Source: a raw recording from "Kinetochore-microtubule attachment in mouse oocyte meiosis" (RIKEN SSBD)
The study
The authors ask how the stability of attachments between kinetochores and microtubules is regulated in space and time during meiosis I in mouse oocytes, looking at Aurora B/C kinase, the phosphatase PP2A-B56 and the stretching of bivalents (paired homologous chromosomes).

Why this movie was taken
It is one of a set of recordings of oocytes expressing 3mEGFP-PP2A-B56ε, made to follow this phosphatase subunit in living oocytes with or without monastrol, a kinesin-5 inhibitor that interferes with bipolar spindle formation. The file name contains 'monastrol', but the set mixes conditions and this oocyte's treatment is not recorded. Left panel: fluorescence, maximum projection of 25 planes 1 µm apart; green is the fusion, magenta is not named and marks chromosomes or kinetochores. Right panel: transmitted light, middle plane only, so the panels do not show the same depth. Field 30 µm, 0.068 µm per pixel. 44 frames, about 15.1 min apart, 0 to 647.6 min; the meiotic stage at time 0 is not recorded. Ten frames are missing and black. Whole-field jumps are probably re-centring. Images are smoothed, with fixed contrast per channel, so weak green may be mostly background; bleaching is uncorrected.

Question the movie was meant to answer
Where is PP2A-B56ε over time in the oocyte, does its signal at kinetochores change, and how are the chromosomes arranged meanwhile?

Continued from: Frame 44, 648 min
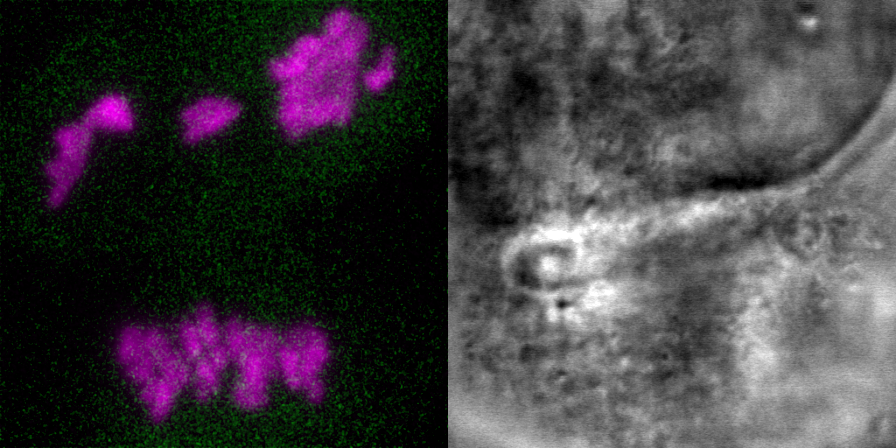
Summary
Meiosis I must attach paired homologues to opposite spindle poles. In other work, Aurora B/C destabilises attachments and PP2A-B56 opposes it. This oocyte began in prophase arrest (0 min), and by 45 min its nuclear envelope had broken down, its chromatin had condensed and PP2A-B56ε had formed chromosomal foci. Bivalents individualised by 136 min and regrouped without a plate at 151 min. Stretching between opposed foci began at 166-181 min, spread to most bivalents by 211-226 min, and gave a loose metaphase-like plate by 392 min. The approaching cortex suggests that the spindle migrated. Anaphase I fell unseen between 407 and 437 min, when two chromosome sets appeared. The chromosomes stayed condensed, as expected on passing directly into meiosis II. One group scattered, partly aligned at 542 min, loosened by 617 min and formed a plate-like band at 648 min, while the other chromosomes lay across a cell boundary, probably in the polar body. Microtubules, kinase activity and attachments were never visible.

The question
The movie answers this partly. PP2A-B56ε is diffuse and largely excluded from the nucleus at 0 min, then concentrates at probable centromeres or kinetochores from 45 min. Foci are near their brightest from 60 to 181 min, on unaligned chromosomes and at both ends of the first stretched bivalents, so recruitment needs neither alignment nor stretch. Their contrast dims in step with the cytoplasm to 226 min, then falls by about a quarter by 286-301 min while the cytoplasm barely dims, and stays roughly level through alignment to 407 min. Clear foci are gone by 437 min. About eight to eleven weak ones, at most roughly half as bright as at 407 min, appear at 512 and 542-557 min, and none is clear on the band at 648 min. In three companion oocytes of the set, foci instead kept brightening for hours while the cytoplasm faded, so bleaching need not make foci dim; expression, timing and treatment may differ between oocytes. Two of those companions kept kinetochores facing inward, unstretched and undivided to the end, as kinesin-5 inhibition would predict. This oocyte did not, so it was probably untreated or only weakly inhibited, but its treatment is unrecorded.

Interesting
1. Bivalents stretched (181-226 min) well before they gathered (392 min), and rounded ones stayed at the sides. Stretching before alignment, and earlier in the inner spindle, is also reported in other mouse oocytes (PMC12457643), where reduced kinesin-5 prevents stretching in the outer spindle. The order is fairly certain; whether it is normal or reflects partial inhibition is not. Test: track kinetochores and microtubules in oocytes with recorded monastrol doses and washout.

2. PP2A-B56ε foci dimmed as bivalents matured, disappeared around anaphase I and returned only weakly in meiosis II. A companion oocyte also lost most of its focus signal within one 15 min step at anaphase, so the drop is repeatable and probably not a depth effect. Recruitment may differ between divisions, perhaps through BubR1 or shugoshin. The loss at anaphase is fairly sure; true absence in meiosis II is uncertain. Test: begin imaging in meiosis II to limit bleaching, and immunostain B56, BubR1 and SGO2 with a centromere marker.

3. The probable polar body was large (roughly 25-28 µm in outline at 437 min) and apparently held a dense set, a side chain and a single body, while the oocyte kept the band. Poor spindle positioning is possible. The two sides cover similar projected areas at 648 min (about 74 and 69 µm²), which argues against grossly unequal segregation but cannot exclude an error in one or two chromosomes. Confidence is low to moderate. Test: membrane-labelled 3D imaging and kinetochore counts in both cells.

